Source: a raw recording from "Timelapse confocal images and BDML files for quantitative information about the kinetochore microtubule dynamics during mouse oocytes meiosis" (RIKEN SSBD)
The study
The authors film live mouse oocytes in meiosis I to examine how Aurora B/C kinase and PP2A-B56 phosphatase regulate the attachment of kinetochores to microtubules.

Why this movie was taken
It is one oocyte of a series made to follow kinetochores and chromosomes in an experiment with the Aurora B/C inhibitor AZD1152. The archive labels every oocyte of the series as treated, but untreated controls may be included, so this oocyte's treatment is unconfirmed; dose and time of addition are unknown. Green is mEGFP-CENP-C (kinetochores), red is H2B-mCherry (chromosomes); microtubules are not labelled. Single panel, 121 consecutive time points at an unknown interval. Each frame is a maximum projection of 17 planes 1 µm apart, so depth is lost; the field is 30 µm wide (0.059 µm per pixel, enlarged 2x), not the whole oocyte. Four segments are joined, and the file order was reversed, by inference, to play forwards. The field seems to be re-centred during imaging: sudden whole-field shifts are probably not chromosome movement, and chromosomes can leave the imaged volume. Contrast is fixed, without registration or bleaching correction; faint speckle is noise.

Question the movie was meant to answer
How do the positions and arrangement of chromosomes and kinetochores change, if at all, during meiosis I in this oocyte?

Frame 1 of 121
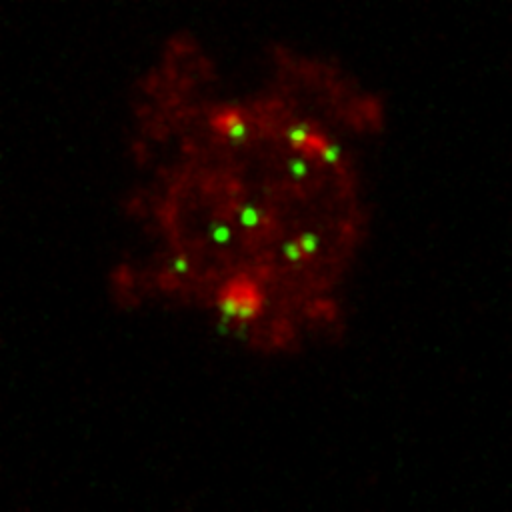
This is a mouse oocyte in meiosis I, carrying 20 bivalents: paired homologs held together by crossovers and by cohesion between sister chromatids. H2B-mCherry marks the chromatin, and mEGFP-CENP-C marks the inner kinetochores. In normal meiosis I, the two sister kinetochores of each homolog act as one unit, and the bivalent is stretched on the spindle once its homologs attach to opposite poles. Aurora B/C destabilises wrong attachments by phosphorylating kinetochore proteins, and PP2A-B56 counteracts this so that correct attachments can hold. AZD1152 would remove the kinase side of that balance, but whether this oocyte received it is unconfirmed.

The oocyte appears to be still in prophase arrest, or only just leaving it, because its chromatin is a diffuse cloud about 16 µm across with no separate bivalents. Chromatin seems to rim a darker, roughly 10 µm sphere, probably the nucleolus. CENP-C forms only about a dozen foci, well short of the 40 expected if every homolog's kinetochore were resolved. Centromeres are therefore probably clustered, although overlap in projection or loss from the imaged depth could contribute. Several foci sit beside dense H2B clumps, probably chromocenters, where the heterochromatin next to mouse centromeres gathers. Nothing suggests spindle alignment yet.

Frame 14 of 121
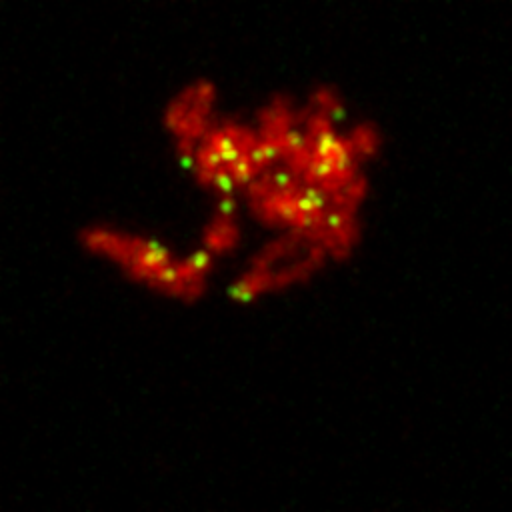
The oocyte has left prophase arrest: its chromosomes are condensing, and the nucleus has probably broken down. At first chromatin stays diffuse around the presumed nucleolus, while centromere clusters loosen into smaller, dimmer CENP-C foci by frame 7. The abrupt step comes between frames 7 and 10, when the dark sphere disappears and H2B brightens as chromatin gathers into a denser, irregular mass. This fits CDK1-driven nucleolar disassembly, condensin activity and envelope breakdown, though no marker here reports them.

By frame 14 roughly two dozen or more CENP-C foci are distinguishable, so centromere clustering was probably a major reason for the low initial count. One chromosome extends from the mass as an elongated loop with CENP-C at its free end, as expected for a bivalent with near-terminal centromeres and arms still joined. Most chromosomes remain tangled, and kinetochores show no shared axis or plate. Early microtubule forces may be moving them, but nothing yet distinguishes AZD1152 treatment from control.

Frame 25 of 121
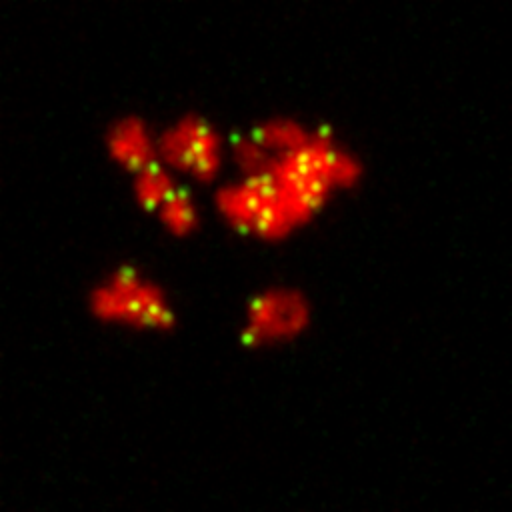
The oocyte appears to be in early prometaphase: its bivalents are compacting, and the tangled mass breaks into separate groups. The earlier loop, roughly 5-6 µm long, shortens into a ring about 3.5 µm across and is free of the mass by frame 21, as expected when condensin compacts homologs still held together by crossovers. Its two kinetochores, presumably one per homolog, move from nearly touching to about 2 µm apart in projection. Both remain on the same side of the ring, so there is no clear evidence of biorientation; compaction or early microtubule forces could have parted them.

Other bivalents peel away from the main mass by frame 25, and about 35 CENP-C foci can now be distinguished, close to the expected 40. In other mouse oocytes, chromosomes spread over a growing microtubule ball at this stage, which probably explains the central gap here. There is still no plate, and this early disorder does not reveal whether AZD1152 is present.

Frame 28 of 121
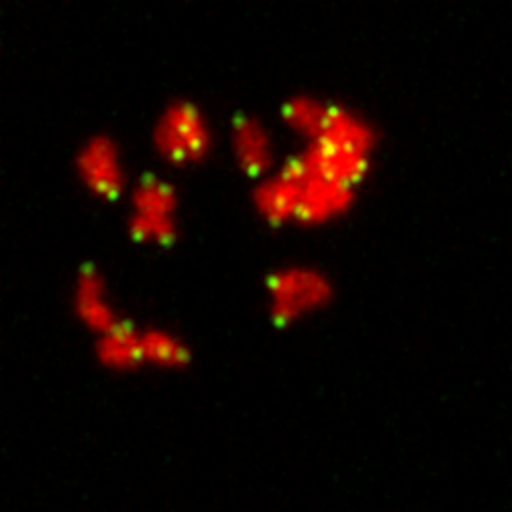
The bivalents keep spreading around a central chromosome-free zone, probably pushed outward by the growing microtubule ball. The group on one side of this gap unfolds into a chain, while the main mass on the other side shrinks as one slender bivalent leaves it.

That bivalent now has CENP-C at both ends, about 3 µm apart, the clearest end-to-end arrangement so far. Between frames 27 and 28, a neighbouring body rearranges abruptly: four foci bunched near its middle move to its four corners. Four foci suggest two overlapping bivalents, each perhaps being stretched, although rotation in projection could look similar.

Others behave differently. The outermost bivalent keeps both kinetochores at the end facing the gap. The former ring also keeps its pair on the gap-facing side, their separation fluctuating at about 2-3 µm without steady stretching. Kinetochores are therefore probably engaging microtubules from the central zone, but the bivalents share no axis. Whether attachments are stable or correct, and whether AZD1152 is present, cannot yet be judged.

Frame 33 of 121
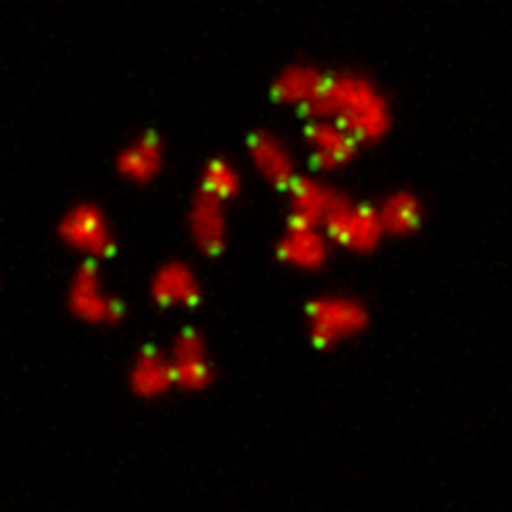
The bivalents continue to disperse in prometaphase, and individual ones are now resolving out of the mass. The chromosome array widens from about 18 to 21 µm, as expected if a growing microtubule ball and motors acting on chromosome arms spread them. The main mass opens between frames 30 and 32 into an arc and a lower cluster, and one bivalent escapes outward by frame 33.

The four-cornered body parts into two bivalents at frame 29, each with its kinetochore pair on the side away from the other. The corner pattern was therefore mostly neighbours abutting by their arms, and my suggestion of stretching does not hold. The other four-focus body also separates, into a compact bivalent and an elongated one with CENP-C at opposite ends, about 3.7 µm apart.

The slender bivalent keeps its roughly 3 µm span, while the former ring still holds both kinetochores on the gap-facing side. Some bivalents may be under tension, but end-to-end geometry alone cannot prove biorientation. There is no common axis, and treatment remains undecided.

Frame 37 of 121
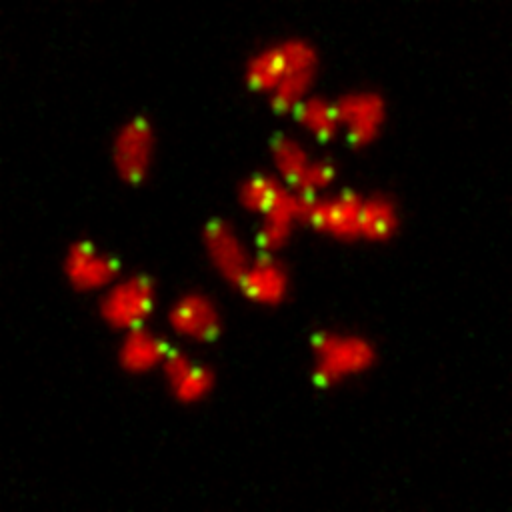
The bivalents are still in prometaphase but are now being moved individually, which suggests that most are engaging microtubules. The arc of chromatin breaks up within a frame, and by frame 37 about 18 of the 20 bivalents can be told apart. The clear central gap closes as bivalents from both sides approach each other, leaving a loose, slanted band about 21 µm long. This may be an early chromosome belt around a spindle, but bivalents outside it and varied orientations mean there is no plate.

The elongated bivalent tilts while keeping its kinetochores about 3.6 µm apart, as expected if opposing pulls hold it. An isolated bivalent goes from 1.7 to 3.2 µm, mostly by frame 34, and its chromatin dims; it is either stretching or turning into view. The slender bivalent shortens to about 2.3 µm, so its span was not stably maintained in projection. Another peripheral bivalent keeps both kinetochores facing inward, perhaps not bioriented. Such mixed behaviour occurs in normal prometaphase, so treatment remains undecided.

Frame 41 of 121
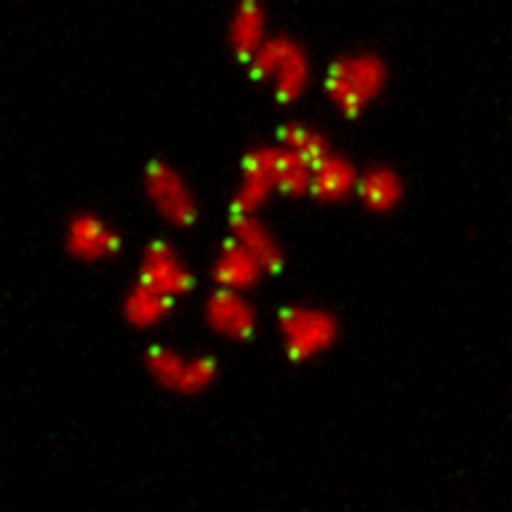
A shared axis begins to emerge among some bivalents, the first hint that the microtubule array may be becoming bipolar. The isolated bivalent swings steadily by about 40°, and a compact one, the lower of the two that parted at frame 29, by about 20°, bringing both close to the tilt of the elongated bivalent. This axis runs roughly across the loose chromosome band, as expected for homologs facing opposite poles. The elongated bivalent stays about 3.6-3.8 µm long, while the isolated one reaches 3.6 µm. The compact one goes from about 1.9 to 2.7 µm, its kinetochores now near opposite ends although they lay on one side at frame 33. This is probably tension, though rotation in depth could add.

The rest remain disordered. The outermost body resolves into two bivalents, one with end-to-end kinetochores and one arched with both facing inward. Another curved bivalent spreads its kinetochores from about 1.7 to 3.2 µm, mostly by frame 39. A peripheral bivalent moves toward the group with both kinetochores leading, perhaps pulled toward the same side. Biorientation is therefore not established, and treatment remains undecided.

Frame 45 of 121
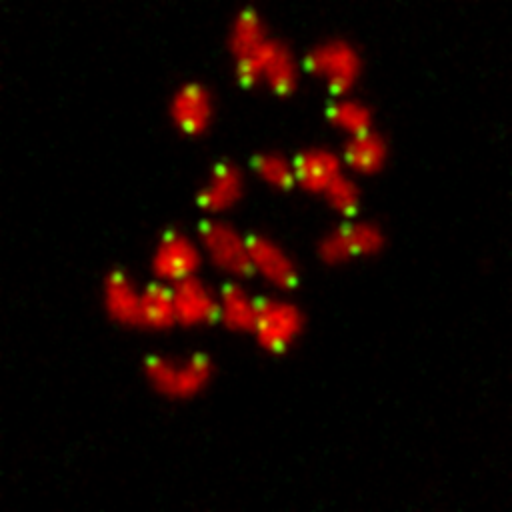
The bivalents are still in prometaphase, but local alignment strengthens where the shared axis first appeared. The isolated bivalent moves inward and settles beside the elongated one, their centres closing from about 6 to 3 µm. Both lie almost parallel, their kinetochores remaining about 3.4-3.8 µm apart, and the compact bivalent shares their tilt. This supports stretching along one emerging spindle axis more than chance rotation, though attachments are not visible.

Alignment is not general. The crowded central cluster opens between frames 41 and 43, releasing a bivalent that travels outward with a kinetochore at each end, so end-to-end geometry does not guarantee congression. The lower arched bivalent still holds both kinetochores facing the group. Another shows two central kinetochores with chromatin spreading sideways, perhaps because a crossover lies near its centromeres.

About 40 CENP-C foci are now distinguishable, consistent with 20 intact bivalents and sister kinetochores remaining close together. There is no plate, and treatment remains undecided.

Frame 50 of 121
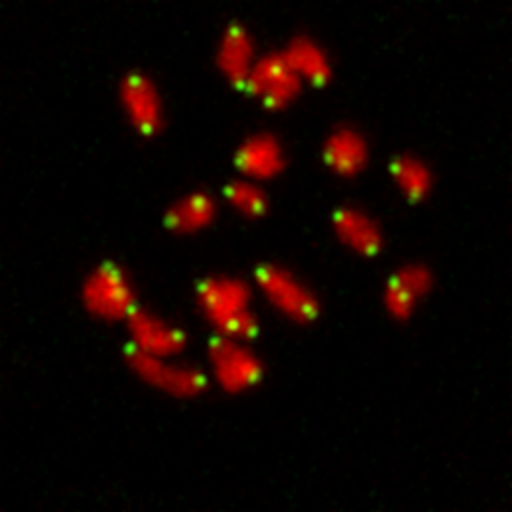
The bivalents are still in prometaphase, and more of them now come under apparent tension along a shared axis. Clearest is the lower arched bivalent: from frame 47 its kinetochores part steadily from about 2.7 to 4.5 µm while its chromatin straightens, as if opposing pulls are converting an inward-facing pair toward biorientation. A solitary peripheral bivalent also slims and lengthens from about 2.1 to 3 µm, mostly at frame 47, though rotation could add.

Roughly half of the bivalents now tilt the same general way. The elongated and formerly isolated ones slide over each other in projection, with two CENP-C foci at each end about 3.5 µm apart, so both keep their stretch.

Position is not following orientation: the array broadens across the former band from about 16 to 20 µm, so my frame 37 suggestion of an early chromosome belt weakens. Several bivalents, including two near the upper centre, keep both kinetochores on one side. There is no plate, and treatment remains undecided.

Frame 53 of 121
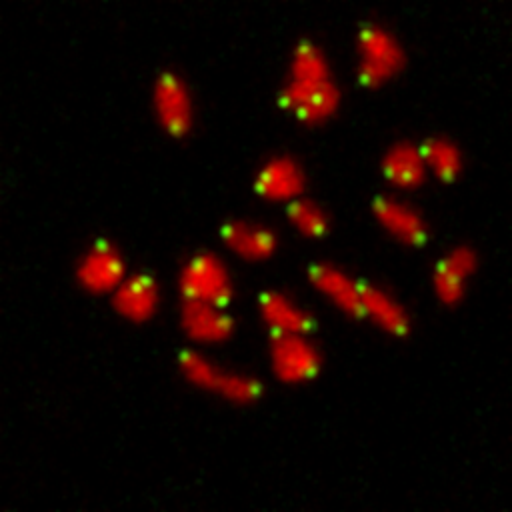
All 20 bivalents can now be counted, each still joined and carrying two kinetochore signals. They remain in prometaphase, with individual orientation still running ahead of congression. The two long, overlapping bivalents slide apart along their shared axis, their centres becoming about 3.5 µm offset by frame 52 and closing slightly by frame 53. Each stays about 3.5 µm long, as expected if opposing pulls keep it stretched while a net force shifts the whole bivalent.

The lower arched bivalent holds its span at about 4.6 µm as its chromatin thins, strengthening the case for sustained tension. Left of centre, another bivalent swings by nearly 50°, mostly after frame 51, toward the common tilt and lengthens slightly to about 2.2 µm.

Others lag: the leftmost body resolves into two rounded bivalents, each with both kinetochores on one side, and the upper-central one keeps its pair about 0.6 µm apart. These may not be bioriented, though a view along the axis could mimic this. There is no plate, and treatment remains undecided.

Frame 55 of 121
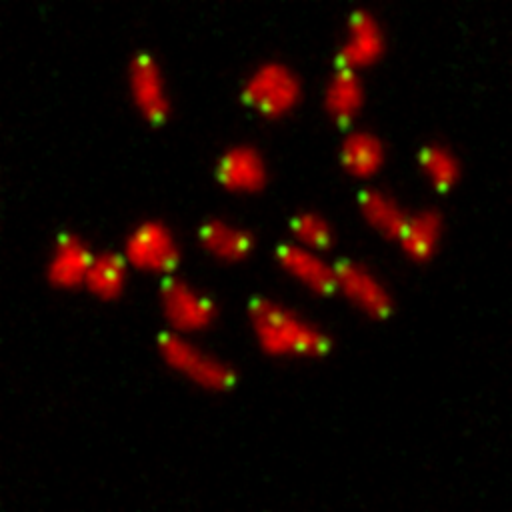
The bivalents remain in prometaphase, and individual ones are still being carried over microns while the stretched ones keep their length. Near the top, the overlapping pair separates by frame 55 as one bivalent slides about 4 µm from its rounded neighbour, holding roughly a 3 µm span. This fits opposing pulls maintaining tension while a net force shifts the whole bivalent. The two long bivalents first overlap more, then part again to about 3.6 µm offset, so they move back and forth along the shared axis rather than steadily.

Position changes are not uniformly directed. A right-hand peripheral bivalent moves in against an aligned one, mostly by frame 54, and two lower bivalents come to overlap with similar tilts. Meanwhile, stacked bivalents left of centre separate, and two touching neighbours at the upper right move apart.

The upper-central bivalent keeps its kinetochores one-sided, about 0.7-0.8 µm apart. All 20 bivalents remain joined, without a plate, and treatment remains undecided.

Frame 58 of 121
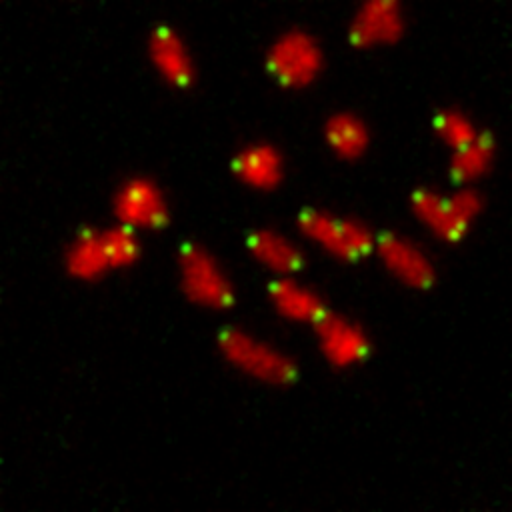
The bivalents are still in prometaphase, and two more now behave as if gaining tension along the shared axis. The clearest lies left of the aligned group: its kinetochores part steadily from about 2.6 to 3.8 µm and shift from one side of the chromatin toward opposite ends, as expected if it is becoming bioriented. Its neighbour nearer the centre goes from 2.3 to about 2.9 µm, mostly by frame 57. The arched bivalent holds its span near 4.5 µm.

Tension still does not fix position. Two lower bivalents lie side by side until frame 57, then slide nearly end to end, each remaining about 3 µm long. One upper-right bivalent travels roughly 8 µm relative to its rounded neighbour by frame 57, joins the peripheral bivalent and apparently passes it, probably carried along microtubules.

The upper-central bivalent keeps its kinetochores one-sided, about 1 µm apart. All 20 bivalents remain, one now clipped by the field edge. There is no plate, and treatment remains undecided.

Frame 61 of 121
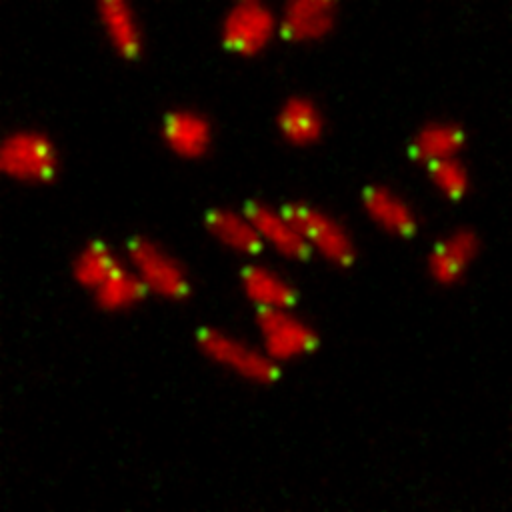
The bivalents are still in prometaphase, but stretched and one-sided ones are now sorting apart, as expected if a bipolar spindle holds some bivalents while others are attached toward one pole or not stably attached. A stretched bivalent, about 3.4-3.8 µm long, slides roughly 3.5 µm along the shared axis, mostly by frame 60, joining two others so that three lie parallel. Another leaves its one-sided neighbour on the right at frame 59 and keeps a span near 3.2 µm. The lower pair that had slid end to end returns to partly side by side, so these are excursions, not steady congression.

Meanwhile the rounded bivalent at the left moves outward about 6 µm, mostly by frame 60, with its kinetochores trailing, perhaps as motors push its arms. It and several upper rounded bivalents point their kinetochores toward a shared empty region, possibly near a forming pole. There is no plate, and treatment remains undecided.

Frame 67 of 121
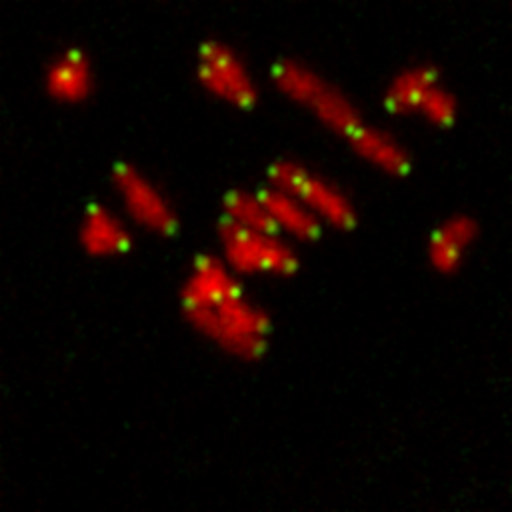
A plate is starting to form in this late-prometaphase oocyte: position is beginning to follow orientation. Stretched bivalents lie side by side, with about six now stacked in the central group. Together with their neighbours they make a loose row, roughly 17 µm long, across the shared axis. This fits opposing forces balancing near the equator of a bipolar spindle.

The row is still fluid. One left-group bivalent moves beside the arched one at frame 63. The rounded bivalent that had drifted off the left edge apparently returns at frames 64-65, both kinetochores now leading, and reaches the left group, as if pulled toward one side. By frame 67 one member of that group, possibly the same one, joins the lower pair.

The clearest gain in tension is at the top, where one of two rounded bivalents appears to open out. Its kinetochores reach about 5.3 µm apart by frame 64 and stay roughly 5.5-6.3 µm apart. This looks like a one-sided attachment being converted to biorientation, though field-edge clipping blurs its identity.

The right-hand peripheral bivalent and two rounded upper ones remain one-sided. One bivalent has left the field. Treatment remains undecided.

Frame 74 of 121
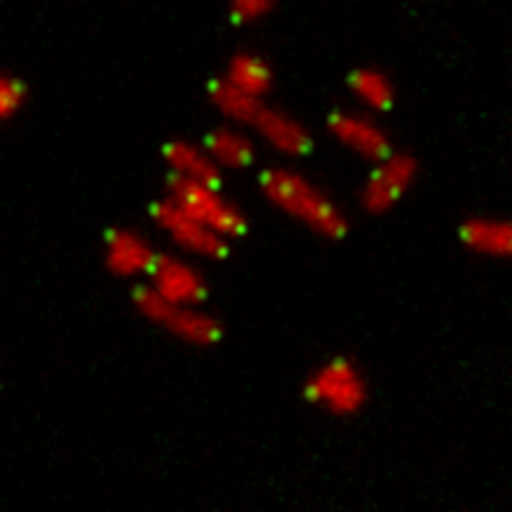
The plate gains order while some bivalents still fail to hold position, so this oocyte remains in late prometaphase. Mostly after frame 69, the two left-hand bivalents close on the central stack, and the elongated one covers about 5 µm to slot in parallel by frame 73. Seven or more bivalents now lie side by side, with their CENP-C foci falling into two loose rows facing opposite ways, as expected when opposing pulls balance near a spindle equator. The longest bivalent keeps a span of roughly 6 µm, supporting sustained tension.

One rounded bivalent does the opposite: it leaves the lower group by frame 69 and lies about 10 µm away by frame 72. It may be the one that approached from the opposite side at frame 65, and so may have crossed the row, though identity is lost in the lower group. Both its kinetochores sit on the trailing side, so it is probably not bioriented; motors may push its arms, or it may have passed a pole it still faces. An upper-right bivalent also drifts outward, off-axis though stretched, while another appears at the right from frame 71. Treatment remains undecided.

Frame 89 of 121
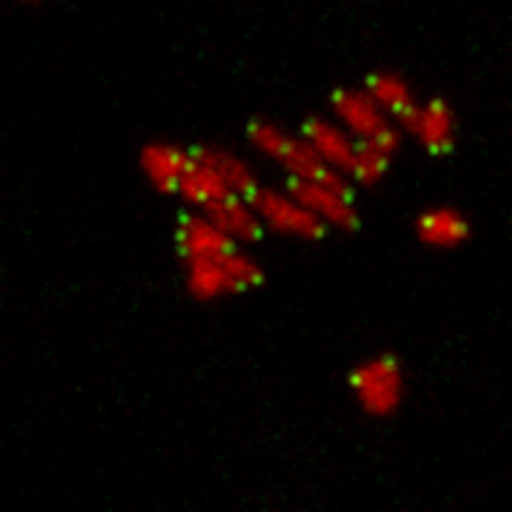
The oocyte gathers most of its bivalents into one fairly continuous plate, approaching metaphase I without yet completing it. The gap between the central stack and the right-hand group closes, mostly after frame 84, and an off-row upper bivalent apparently slots in by frame 89. Several plate bivalents now span about 4.4-4.7 µm, with CENP-C in two opposing rows, as expected when opposing pulls balance.

Position is still not secure. The right-hand bivalent touches the row's edge at frame 80 and overlaps it from frame 81. Apparently the same one lies parallel to the row at frame 88, its kinetochores about 3.6 µm apart, but by frame 89 it stands off with them only 1.7 µm apart, as if one side's pull had been lost or it had turned in depth. A rounded one apparently moves in about 8 µm from the left edge after frame 87, both kinetochores leading, as if pulled toward one side. The distant lower bivalent turns its kinetochores to roughly opposite ends by frame 79, then shows both on the plate-facing side again, so it probably lacks stable biorientation, though rotation could mimic this. Another rounded bivalent leaves the field at the top. Persistent stragglers could reflect weak error correction, but untreated oocytes can have them too, so treatment remains undecided.

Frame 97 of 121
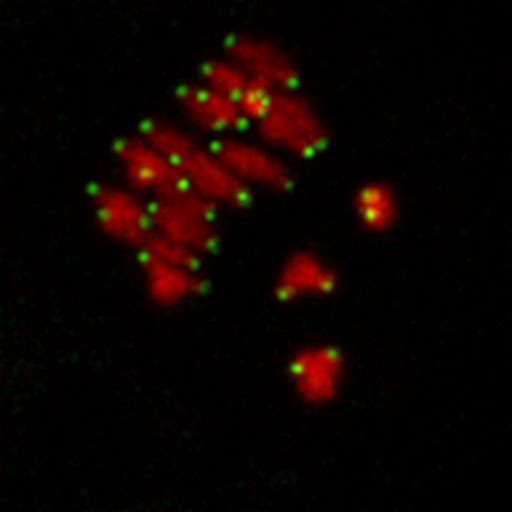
A bivalent appears to be hauled right through the plate toward one pole, so most of the row is nearing metaphase I while error correction is still incomplete. The rounded bivalent that entered from the left edge, kinetochores first, disappears into the crowd after frame 90. By frame 93 one emerges from the opposite face with both kinetochores still leading, about 2 µm apart, then sits several microns beyond the row by frame 97. If it is the same one, both homologs are probably attached toward the same pole.

Two other stragglers lie on this side: the right-hand one that left the row by frame 89, which has not rejoined, and the distant lower one. At frame 97 the lower one's kinetochores face the plate, while the newcomer's face away from it. They thus point toward each other, probably at a pole between them.

Meanwhile a different bivalent, at the far right end of the row, comes away at frame 92 but rejoins by frame 93, and a gap near it largely closes by frame 97. Plate bivalents lie parallel, several about 4-5 µm long, so opposing pulls probably persist. Aurora B/C inhibition could preserve such same-pole attachments, but treatment remains undecided.

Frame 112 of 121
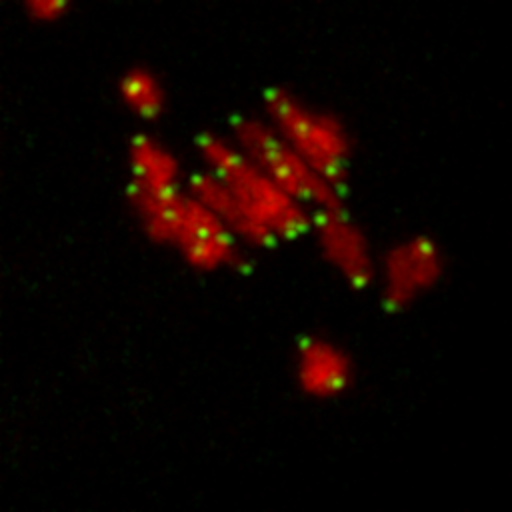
The oocyte still has not reached a secure metaphase I: most bivalents stay parallel and stretched, but attachments are not settling for all of them. The plate's shared axis swings about 35° between frames 104 and 107, then roughly 45° back by frame 112. The distant lower straggler swings around the row in step, by about 30° and then 50°, so the whole spindle, or the whole oocyte, probably rotates; field re-centring cannot mimic that.

One of the three stragglers stretches from frame 102, its kinetochores about 4.4 µm apart at frame 105, yet it lies across the plate's axis, so tension need not mean correct biorientation. It joins the row's end at frame 106, and the smallest straggler reaches the row by frame 107, leaving only the lower one on that side. A rounded bivalent meanwhile comes out from the opposite face at frames 106-107, with paired kinetochores facing back toward the row.

By frame 112 bivalents lie off both faces again, and a stretched one protrudes from the row's edge. Homologs remain joined, so there is no anaphase. Persistent errors fit weak correction, but treatment remains undecided.

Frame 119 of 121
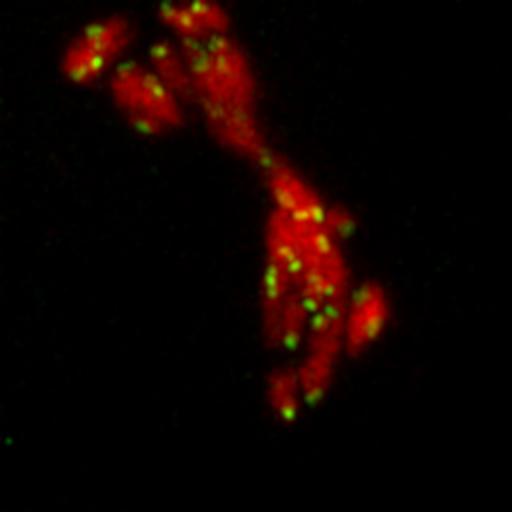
The oocyte enters anaphase I with its attachment errors apparently unresolved. At frame 114 the row is parallel and stretched, but about five bivalents still lie off it, three beyond one face and two beyond the other. Anaphase probably starts by frame 115: the array lengthens along the spindle, CENP-C foci change from round to streaked or double, and slender chromosomes appear with CENP-C leading at one end only. By frame 117 a waist divides the chromatin, and the two masses part from about 10 to 13 µm, centre to centre, by frame 119. They move roughly along the former shared axis, supporting it as the spindle axis. Separase has probably cleaved arm cohesin, releasing crossovers so that homologs can move apart.

Segregation looks disordered. The waist narrows to a thin bridge by frame 119, with a faint CENP-C focus in it, probably lagging or entangled chromosomes. Kinetochores are scattered through each mass, although some trail chromatin behind them. Several bodies remain outside, some with four foci, so overlapping intact bivalents may be among them.

Aurora kinase activity sustains the checkpoint in mouse oocytes, so anaphase despite stragglers fits its inhibition, but normal first meiosis also proceeds with rare misaligned bivalents [PMC3898714], so treatment remains undecided.

